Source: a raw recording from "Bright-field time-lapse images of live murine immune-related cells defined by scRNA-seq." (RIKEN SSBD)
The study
The depositors filmed single live mouse cells in bright field, then isolated each with an automated cell picker and assigned its type by single-cell RNA sequencing. One set covers three cell lines (T cell, leukemia, hematopoietic progenitor); the other covers primary peripheral blood mononuclear cells (CD4+ T, CD8+ T and B cells).

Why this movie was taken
It is one recording of many, in a collection that pairs label-free movies with sequencing-defined cell types. This cell was typed as a primary blood B cell. No treatment, stimulus or control is recorded; medium, temperature and substrate are unknown. Greyscale transmitted light, Nikon Ti2-E, 20x objective, one focal plane; brightness is optical contrast and depends on focus, not a reporter. Single panel, 30 frames, 1 min apart, 0 to 29 min. The field is a 32 x 32 µm crop, enlarged 4x to 0.08 µm per pixel, with fixed contrast and no frames dropped or averaged. The crop appears to be re-centred on the cell in each frame (inferred), so travel across the dish cannot be read from position. Any other cell in view is of unknown type.

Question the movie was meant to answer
What do the outline, size, internal texture and surroundings of this cell look like over 29 min, and do any of them change?

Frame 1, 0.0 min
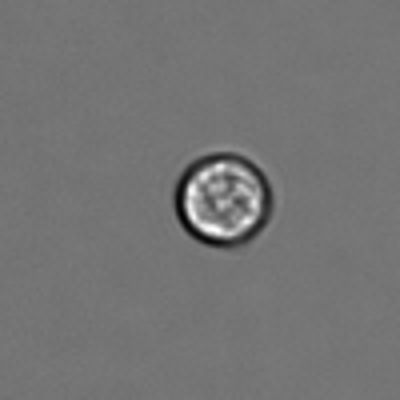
This is a single primary mouse B cell from blood, typed by sequencing after filming, and at the start it is round, intact and alone. Its outline is smooth and nearly circular, about 7.6 to 8 µm across including the dark refractive rim, a size expected of a small resting lymphocyte rather than an enlarged activated blast. In such cells a nucleus packed with condensed chromatin fills most of the volume, leaving a thin shell of cytoplasm with a few mitochondria. The patchy interior probably reflects chromatin clumps and overlying organelles, but one unlabelled focal plane cannot separate them.

The cell's shape depends on cortical actin and myosin pulling against the membrane and internal pressure. Circulating B cells stay rounded until chemokines, adhesion ligands or antigen polarise that cortex, producing a leading edge and a trailing uropod. This cell shows neither, and no blebs, so it looks unpolarised and probably has an intact membrane, although shape alone does not prove viability. No neighbour touches it within this crop.

With no recorded stimulus, the movie asks whether the cell holds this state for 29 minutes, or spreads, polarises, blebs or changes size. Because the crop probably follows the cell, any travel must be read from whether the faint fixed texture of the background slides past it.

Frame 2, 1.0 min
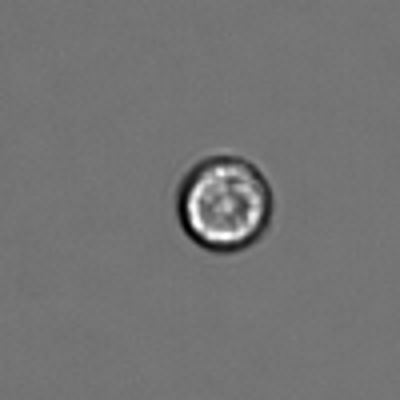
The B cell travels nearly 6 µm in the first minute while keeping its rounded, unpolarised form. The crop holds the cell in place, but the faint fixed texture of the background slides past it by most of a cell diameter. A crawling lymphocyte would normally show a leading edge and a uropod. Without them, drift in a slow current or sliding over a weakly adhesive floor is the likelier cause, although stage movement could look the same.

The interior changes in part: the scattered patches give way to a more concentric arrangement, with a paler centre inside a darker zone and a small bright spot near one edge, while some of the coarse layout carries over. Rolling that far without slipping would turn the cell by about a quarter, which that carry-over makes less likely. Shifting mitochondria and vesicles, a smaller turn or a slight focus change could redraw the rest; wholesale chromatin reorganisation is unlikely at this speed.

The outline stays 7.6 to 8 µm across, with differences near the resolution limit. There is no protrusion or bleb, and no clear swelling or shrinkage.

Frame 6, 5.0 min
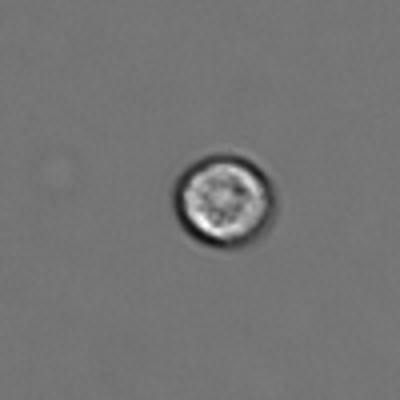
The B cell keeps travelling, at about 6 to 9 µm per minute in a nearly constant direction, while staying round and about the same size. A blurred object, probably out-of-focus debris, enters at 3 minutes and shifts about 9 and 6 µm relative to the cell in successive minutes. It keeps its place on the background texture, so it is the cell that passes it. Such steady motion without a leading edge or uropod suggests passive drift or sliding more than crawling.

One side of the cell's margin now looks different. From 2 to 5 minutes the sharp rim there weakens, and by 4 to 5 minutes a faint, thin fringe extends a fraction of a micrometre beyond it, toward one flank of the direction of travel rather than squarely ahead. A small actin-driven ruffle or a local slackening of the cortex could do this, but so could a tilted cell whose edge leaves focus.

The interior pattern keeps changing, yet from 3 to 5 minutes part of its coarse layout carries over with at most a modest turn. That argues against free rolling over this distance, and fits small turns, organelle movement or focus change better than chromatin remodelling.

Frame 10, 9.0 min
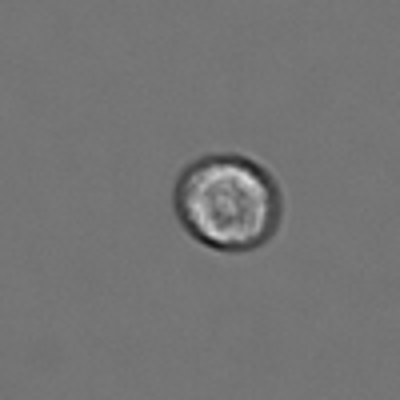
The B cell's edge is changing from minute to minute, but the cell has not polarised, although it travels a further 30 µm or so. At 6 minutes thin grey margins flank opposite sides. They are less distinct at 7 and 8 minutes, when a slight corner appears on the otherwise rounded outline. By 9 minutes a smooth grey band about 1 µm wide borders the side that carried the earlier fringe, with a weaker one opposite, and the cell measures about 8.5 by 7.6 µm. The paler interior barely enlarges, so this is a change at the margin rather than clear swelling.

The dark rim and the bright ring inside it have also faded by about a third since the start. A flatter, slightly spread cell bends light less, but a focus drift would look similar. Local actin-driven spreading of thin cytoplasm is plausible. The two bands lie within about 35° of the line of travel, yet the cell covers only about 2 µm in the minute when they are broadest, after 8 to 12 µm per minute with fainter ones. They therefore do not behave like a lamella driving the motion.

Between 7 and 8 minutes the interior keeps much of its layout with only a slight turn, despite 8 µm of travel, which again weakens free rolling. The darker, rounded central zone at 8 and 9 minutes may be the nucleus, but its boundary cannot be confirmed.

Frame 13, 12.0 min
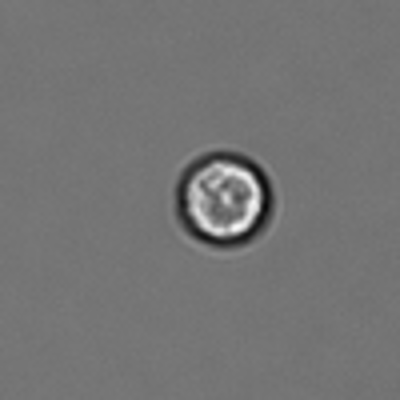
The B cell has drawn in its uneven margins and rounded up again, while still travelling about 10 µm per minute in the same direction. At 10 minutes it is oblong, with a smooth grey margin bulging at one end and a fainter one opposite. By 11 minutes those have gone and a smaller margin lies on a different side. At 12 minutes a uniformly dark rim encloses a nearly circular cell, whose longest width has fallen from about 8.5 to 7.9 µm. The motion does not depend on the margins, since it is as fast without them.

Actomyosin tension in the cortex could pull thin cytoplasm back within a minute or two, making the cell taller at constant volume, so the narrower outline need not mean water loss. A taller cell would also explain the return of the faded rim and inner ring. Rotation could also hide the margins, and a focus shift could sharpen the rim, although focus alone does not easily explain the loss of elongation.

The interior changes strongly each minute: two dark patches split by a pale band become a lobed dark zone around a bright spot. Little of the layout carries over here, so the cell may have turned; moving organelles could contribute. The cell shows no lasting polarity.

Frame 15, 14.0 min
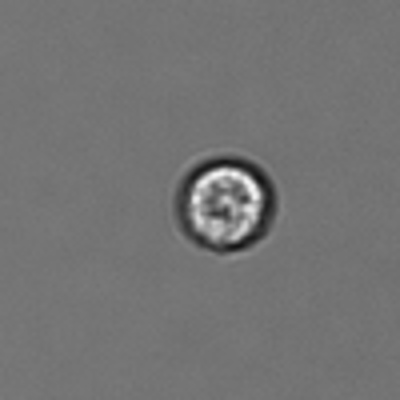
The B cell's rounding at 12 minutes was only brief: a margin is out again by 13 minutes and gone by 14. At 13 minutes a grey fringe, up to about 1 µm wide, lies along one side and ends at a small step where the dark rim resumes. The cell is still travelling at nearly 10 µm per minute, and this fringe faces backward along its path, so it is not a leading edge. So local a break argues against a uniform focus shift, though a tilted or turning cell could still expose such an edge.

If it is a real protrusion, branched actin probably pushed out a thin ruffle that then disassembled or was pulled back. A shallow bleb, inflated by pressure where membrane detached from the cortex, could also come and go this fast, and one-minute sampling cannot separate them.

By 14 minutes the cell is nearly circular and about 8 µm across, with a blunt corner on a different part of its edge. Repeated, reversible changes suggest a live, restless cortex without stable polarity. The interior pattern keeps changing, consistent with turning, organelle movement or focus shifts.

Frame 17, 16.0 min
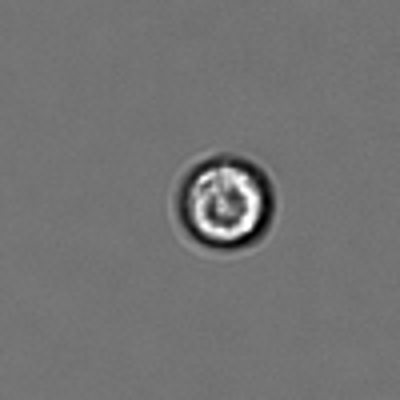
The B cell has rounded up again and this time stays nearly round for two successive minutes. The blunt corner seen at 14 minutes is gone by 15, and a strong dark rim encloses the cell at 15 and 16 minutes as its width eases from about 8 to 7.7 µm. Cortical actomyosin probably drew the loose margin back in, leaving a more spherical, taller cell. A taller cell bends light more strongly, which would deepen the rim and brighten the ring inside it, but a small focus shift would do the same, so this is not evidence of lost volume.

Rounding is not complete quiescence. At 16 minutes the rim weakens at one small point, where a pale streak runs inward to an off-centre, dark, rounded zone with a paler core. That point could be a membrane fold, a tiny protrusion or an underlying organelle. The zone is only about 3 µm across, rather small for the whole nucleus of a resting lymphocyte, which weakens my earlier suggestion that such a zone outlines it.

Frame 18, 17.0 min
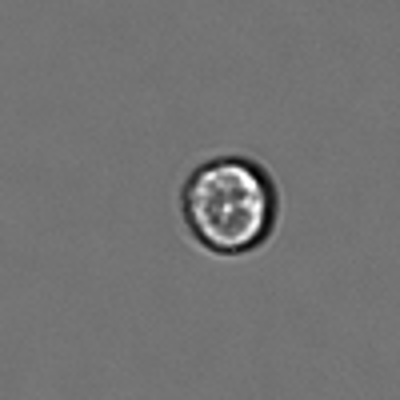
The B cell stays rounded and extends no margin, but its cortex is no longer quite even. The outline changes from nearly circular to slightly oval, about 7.9 by 7.6 µm, and the dark rim thins along one side, where a faint corner appears. The difference is close to the resolution limit, so a slight tilt explains it as well as locally reduced cortical tension. Overall size is unchanged, which argues against marked swelling or shrinkage.

The interior changes more. The compact dark zone of 16 minutes gives way to a broader mottled area, roughly 4 to 5 µm across, with a bright central spot. That breadth is closer to a resting lymphocyte's nucleus, and the mottling could be condensed chromatin, so the smaller zone was probably only part of the nucleus or a focus effect. Rolling or a small focus shift could expose this view within a minute. The weak point in the rim is gone and a similar speck lies nearly opposite, so the first was probably not a lasting protrusion.

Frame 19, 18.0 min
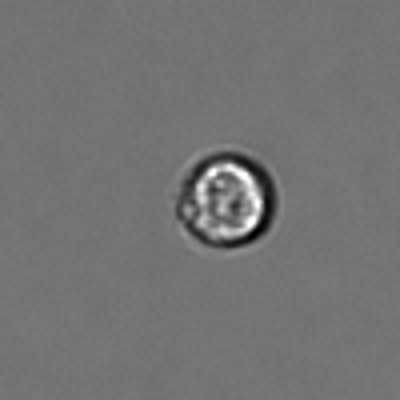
The B cell has pushed out, or picked up, a small rounded bump on the side where its rim thinned at 17 minutes. The bump has a pale core about 1 µm wide inside its own dark border and stands nearly half a micrometre beyond the main outline. A small bleb would fit: where the membrane loosens from a weakened actin cortex, internal pressure inflates it [PMC3989058]. A folded ruffle seen edge-on, a vesicle at the surface or a stuck particle could look the same.

Its position tips the 17-minute thinning somewhat toward a local change in the cortex rather than tilt alone. The rest of the rim stays dark and smooth, and the cell body is not clearly larger, so this is neither general swelling nor the widespread blebbing typical of apoptosis. In known blebs a new actin cortex assembles under the membrane and can contract to pull it back.

The cell travels about 14 µm in this minute. The central bright spot has dimmed, but the coarse mottling keeps much of its layout and orientation. A cell rolling that far without slipping would have turned by more than half, so it is probably being carried or sliding rather than rolling.

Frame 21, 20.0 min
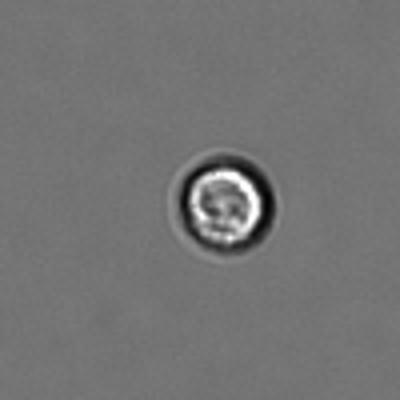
The B cell loses its bump within a minute and is nearly circular again by 19 minutes, with a continuous dark rim about 7.7 µm across. This speed fits a small bleb that actin regrew beneath and myosin pulled in. No freed particle appears nearby, but a particle could have left the crop, or the bump could have turned above or below the focal plane.

At 20 minutes the cell is still close to circular, about 7.9 by 7.7 µm, with a slightly softer rim on one flank. The small difference in width is near the resolution limit, so it gives no evidence of cortical relaxation; no protrusion forms.

The interior keeps a recognisable layout for two frames: a mottled zone about 4 µm wide sits off-centre, with specks and short streaks between it and one side. An eccentric nucleus beside a pocket of organelle-containing cytoplasm is a plausible reading. The pattern fits best if turned by roughly 40° in the plane of view, so a modest turn may account for part of the change. The cell travels about 11 µm per minute meanwhile, too far for free rolling to leave this layout recognisable.

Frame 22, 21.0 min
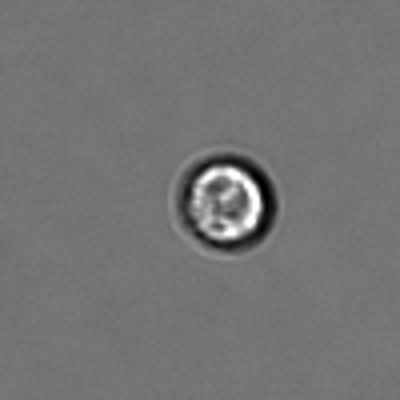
The B cell stays close to round, about 8 by 7.6 µm, with no bump or protrusion, as it moves on by another 10 µm. Its dimensions change by less than the resolution limit, so neither swelling nor shrinkage is evident and cortical tension shows no clear change. The rim is now softest on one flank, beside the speckled pocket, which a slight tilt would explain as well as locally looser cortical actin.

The eccentric layout persists for a third minute, strengthening the reading of a nucleus beside an organelle-containing pocket. It fits best if turned back by about 30°, against the turn of the previous minute, so the cell probably rocks rather than rolling steadily along its path. The speckled pocket now extends farther around that flank, and a dark spot about 1 µm across, possibly an organelle, sits near the rim. A bright bar about 1.5 µm long now crosses the mottled zone. It could be a gap between chromatin clumps, a nuclear fold or an overlying mitochondrion. In-plane turning alone would not create it, so some tilt, organelle movement or a focus shift probably contributes.

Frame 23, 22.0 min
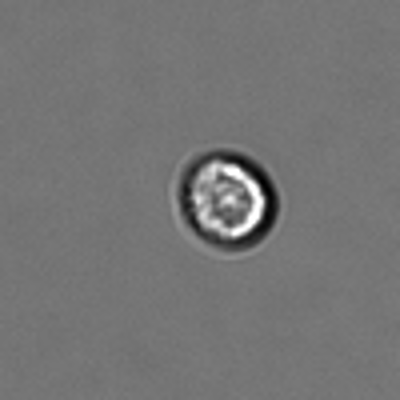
The B cell elongates from nearly circular to an oval of roughly 8.3 by 7.5 µm, its clearest elongation since 10 minutes, with one flank a little flattened and no bump, fringe or leading edge. The long axis lies within about 10° of the direction in which the cell is travelling, at close to 10 µm per minute. A brief front-to-rear stretch by the cortex, drag on a cell that touches the floor, or a tilt could each produce this. Without a distinct front or uropod it is not polarisation. Length grows as width shrinks, so there is no clear swelling or shrinkage.

The cell keeps its eccentric layout for a fourth minute: the mottled zone, about 4 µm across, still lies against one side, and the paler, speckled pocket stays on the same flank. This persistence suggests that the cell has not rolled far since 19 minutes, despite its travel, and supports an off-centre nucleus beside organelle-containing cytoplasm. Within that layout, the bright bar becomes a compact central spot with faint arcs around it, and the dark spot near the rim disappears. An organelle leaving the focal plane, a small turn or a slight focus shift could do this; chromatin remodelling remains less likely at this speed.

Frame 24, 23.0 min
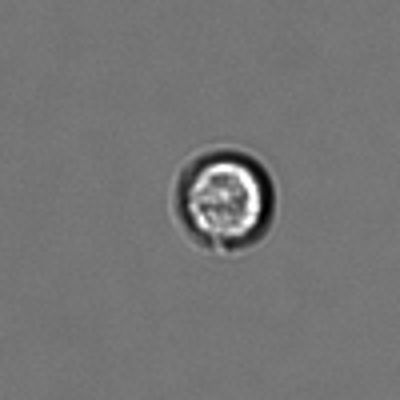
The B cell rounds up again, from the slight oval of 22 minutes to nearly circular at about 7.8 µm, but its edge now has one sharply local irregularity. A pale streak, roughly half a micrometre wide, cuts through the dark rim and ends in a tiny spot at the cell's edge, without clearly projecting beyond it. A membrane fold, a short surface process or a stuck particle would fit. A membrane tear is less likely, because the cell keeps its size and strong contrast. It resembles the break at 16 minutes, so one lasting surface feature may be turning in and out of view, though two brief events are equally possible.

The eccentric layout held since 19 minutes is gone: the mottled zone, still 4 to 4.5 µm across, now looks nearly central, and the speckled pocket is no longer distinct. A roll that brought the pocket above or below the nucleus could do this, as could a cell rounding up and redistributing its cytoplasm. The off-centre nucleus is therefore less certain.

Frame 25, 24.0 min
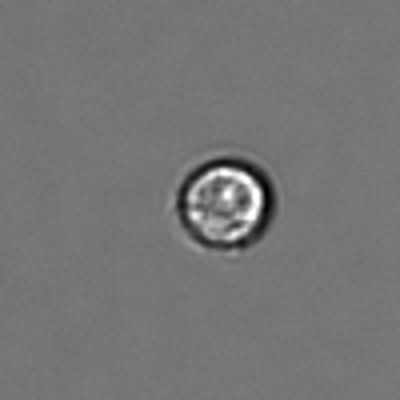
The B cell closes the local break in its edge within a minute, leaving a continuous dark rim with only a faint speck outside it on that side. A fold or short process could have flattened, or a small roll could have carried it out of focus; this brevity gives little support for a lasting surface feature. The outline changes from nearly circular to about 8 by 7.4 µm, but the paler interior widens slightly as the rim thins. Those opposite changes suggest a small height or focus shift more than a loss of volume.

The eccentric layout returns: a mottled zone about 4 µm across, now with a bright spot, lies against one side, and a paler pocket containing a dark streak about 1.5 µm long fills the other. This partly restores the off-centre nucleus doubted at 23 minutes, and the streak could be a mitochondrion in the cytoplasm. Probably a modest roll or focus change hid that arrangement, rather than the nucleus moving to the centre and back.

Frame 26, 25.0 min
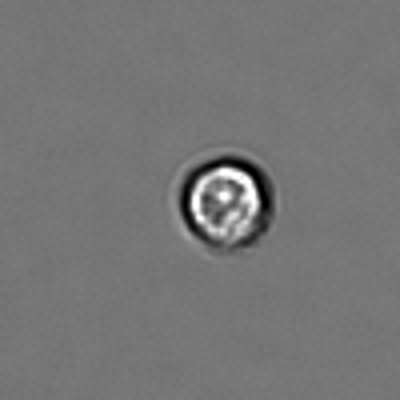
The B cell becomes more evenly round, about 7.6 µm across against 8 by 7.4 µm a minute earlier, but its edge softens over one sector. There the dark rim thins and breaks up over 2 to 3 µm, with a faint grey fringe at one end, while elsewhere the rim and the bright ring inside it strengthen. A uniform focus shift would not split the edge this way. Local loosening of cortical actin, a shallow ruffle, or a tilt that lowers this side could. No bleb or leading edge forms.

The softened sector lies beside the organelle-containing pocket, where the single dark streak has given way to shorter ones. The pocket sits at a somewhat different angle around the mottled zone, so a modest turn is likely. The bright spot stays inside that zone and becomes rounder, further supporting an off-centre nucleus; whether the spot is a chromatin gap, a nuclear fold or an overlying vesicle remains unclear.

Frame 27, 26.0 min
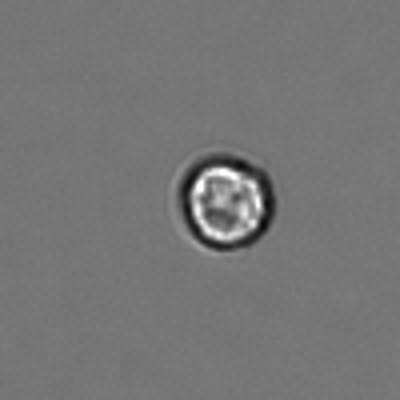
The B cell re-forms a continuous dark rim where its edge had softened, and a shallow dent now appears on a neighbouring part of the outline. Cortical actin may have firmed up the loose side, or a slight turn may have brought it back into focus; the cell stays about 7.5 to 7.9 µm across, so it neither swells nor shrinks clearly. The dent is only a few tenths of a micrometre deep, but the bright ring inside the rim bends with it, which favours a real fold or uneven cortical tension. A low bulge of the flank beside it is also possible.

The speckled pocket now lies behind that flank, with pale streaks along the edge, roughly an eighth of a turn from its earlier position and in the same sense as the turn of the previous minute. Meanwhile the cell's travel drops to under 3 µm, from about 10 µm per minute earlier, so this turning does not depend on fast travel. The bright spot has faded into a diffuse pale area between darker patches. In-plane turning would move the spot, not dissolve it, so some tilt, organelle movement or focus shift probably contributes.

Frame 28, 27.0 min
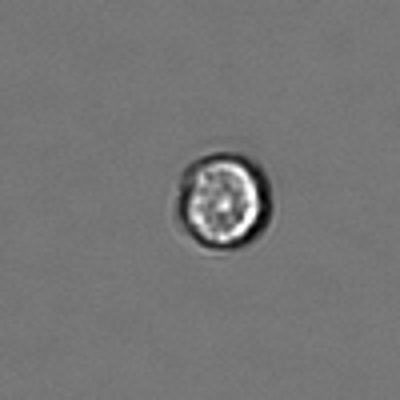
The B cell smooths out its dent within a minute, and its edge softens on roughly the opposite side. There the dark rim turns grey over about 2 µm and the bright ring inside it breaks up, while the far rim becomes thicker and darker. Cortical tension could have evened out the dent as actin loosened elsewhere, but this opposed pairing also fits a cell that has tilted or rolled. No bleb or leading edge forms, and the cell, about 7.7 by 7.9 µm, shows no clear swelling or shrinkage. It moves only about 3 µm in this minute, so its earlier travel is dying away.

The interior favours some roll: fine specks now lie beside the softened edge, and the flank that held the pocket at 26 minutes has a strong, continuous ring. If those specks are the same organelles, the pocket has moved most of a half-turn, although different organelles may simply have come into focus, and no simple in-plane turn matches the two views. A bright spot just under 1 µm wide is back within the mottled zone, close to the cell's centre. It could be a lasting nuclear feature, a vesicle, or light concentrated on the axis of a rounded cell.

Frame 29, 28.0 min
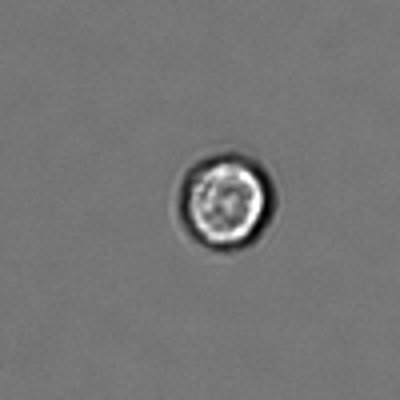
The B cell has almost stopped travelling: it moves less than 1 µm in this minute, after covering about 9 µm per minute for most of the recording. A current may have died away, the cell may have reached a level part of the floor, or it may have begun to adhere; it has not spread, so nothing in its shape favours adhesion.

The cell restores most of its softened edge, leaving the dark rim continuous and only slightly paler over about 1 µm. Cortical actin could have firmed up there, or a small tilt could have brought that side back into focus. The cell is now about 7.8 by 8 µm, within its usual fluctuation, so this is not evidence of swelling, and no bleb or leading edge forms.

The organelle-containing pocket probably stays where it was: specks and short pale streaks still lie just inside the recovering flank, and the opposite rim remains the thicker one. The edge can therefore recover without a large turn. Beside the pocket, the bright spot has dimmed into a broader pale patch partly enclosed by a dark arc. A slight focus shift or a moving vesicle could do this; it is too brief to suggest chromatin remodelling.

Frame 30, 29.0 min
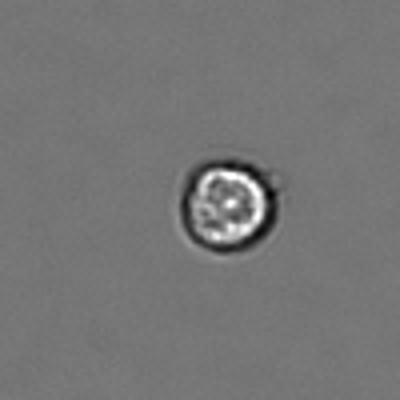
The B cell stays nearly still, moving about 1 µm, and rounds on at about 7.6 by 7.9 µm, but it may have turned on the spot. Its speckled pocket, now with a dark streak about 1 µm long, lies roughly a sixth of a turn farther around the mottled zone, and the strongest part of the bright inner ring shifts the same way by somewhat less. This favours the whole cell rotating over organelles moving alone, but only weakly, since the finer interior pattern does not match after any simple turn. The compact bright spot returns in the mottled zone, again close to the cell's centre. A lasting structure passing through focus could do this, but so could light concentrated on the axis of a rounded cell.

A faint speck about half a micrometre wide sits just outside the rim opposite the pocket; a tiny bleb, short process or stuck particle would fit.

Over 29 minutes the cell stays intact and small, without lasting spreading, polarity or clear swelling, yet it travels about 230 µm along a nearly straight path before halting. Its edge and interior keep changing reversibly even at rest, so travel is not needed for them; cortical activity, turning on the spot, organelle movement and focus shifts cannot be fully separated here.

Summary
This resting-sized mouse B cell stays small, intact and unpolarised for 29 minutes, yet it travels about 230 µm before almost stopping. The crop follows the cell, but the background's fixed texture slides past it at about 9 µm per minute, in a nearly straight line, until 24 min, then slows to about 1 µm per minute by 28 to 29 min. Naive T cells can crawl as fast in lymph nodes, at over 10 µm per minute but without a fixed direction [PMC4865483]. This cell has no lasting leading edge or uropod, so drift or sliding is likelier than crawling.

Its edge and interior change reversibly almost every minute. Thin margins appear on changing sides (4 to 10 min) as the rim and inner ring fade by about a third, and the cell rounds up and regains contrast by 12 min. A rear-facing fringe comes and goes (13 min), as does a bump of nearly half a micrometre, possibly a bleb (18 min). The cell is briefly oval at 22 min, with edge softening (25 and 27 min) and a shallow dent (26 min). From 19 min a mottled zone, probably the nucleus, usually lies beside a speckled pocket, probably cytoplasm with organelles; the pocket's angle suggests modest turns (19 to 21 and 24 to 26 min). Focus shifts or tilt could explain part of every change in appearance.

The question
The movie answers this partly. The outline stays round to slightly oval, with brief irregularities (9, 13, 18, 22, 23 and 26 min). The cell remains about 7.3 to 8.6 µm across, rim included, with no clear swelling or shrinkage; height and volume are unmeasured. Internal texture clearly changes, but the cause is unresolved. No neighbouring cell makes contact. The cell passes a blurred, stationary object at 3 to 5 min, and a faint speck lies at its edge at 29 min. Nothing here shows a response to a stimulus or what distinguishes B cells from T cells.

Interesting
First, the round cell travels far and straight. Drift in a current, or sliding down a sloping floor, could do this; my confidence in passive motion is moderate. Stage movement is not excluded, although another B cell from this plate stayed nearly still. Beads and dead cells filmed alongside, with and without actin inhibition, would test it.

Second, travel probably does not mean rolling. Coarse interior layout survives steps of 8 to 14 µm (16 to 18 min), which rolling without slipping should erase, and that nearly still B cell changed its interior at least as fast. My confidence is moderate. A fixed surface bead, DNA and mitochondrial dyes and fast z-stacks would separate turning from organelle movement.

Third, a bright spot recurs near the cell's centre (17, 22, 24, 25, 27 and 29 min). It could be a nuclear fold or chromatin gap, a vesicle, or light concentrated on the axis of a round cell; my confidence in one structure is low. Z-stacks with nuclear-envelope and vesicle labels would locate it. The 18-minute bump could be a bleb, ruffle or stuck particle; membrane and F-actin imaging every few seconds would tell.

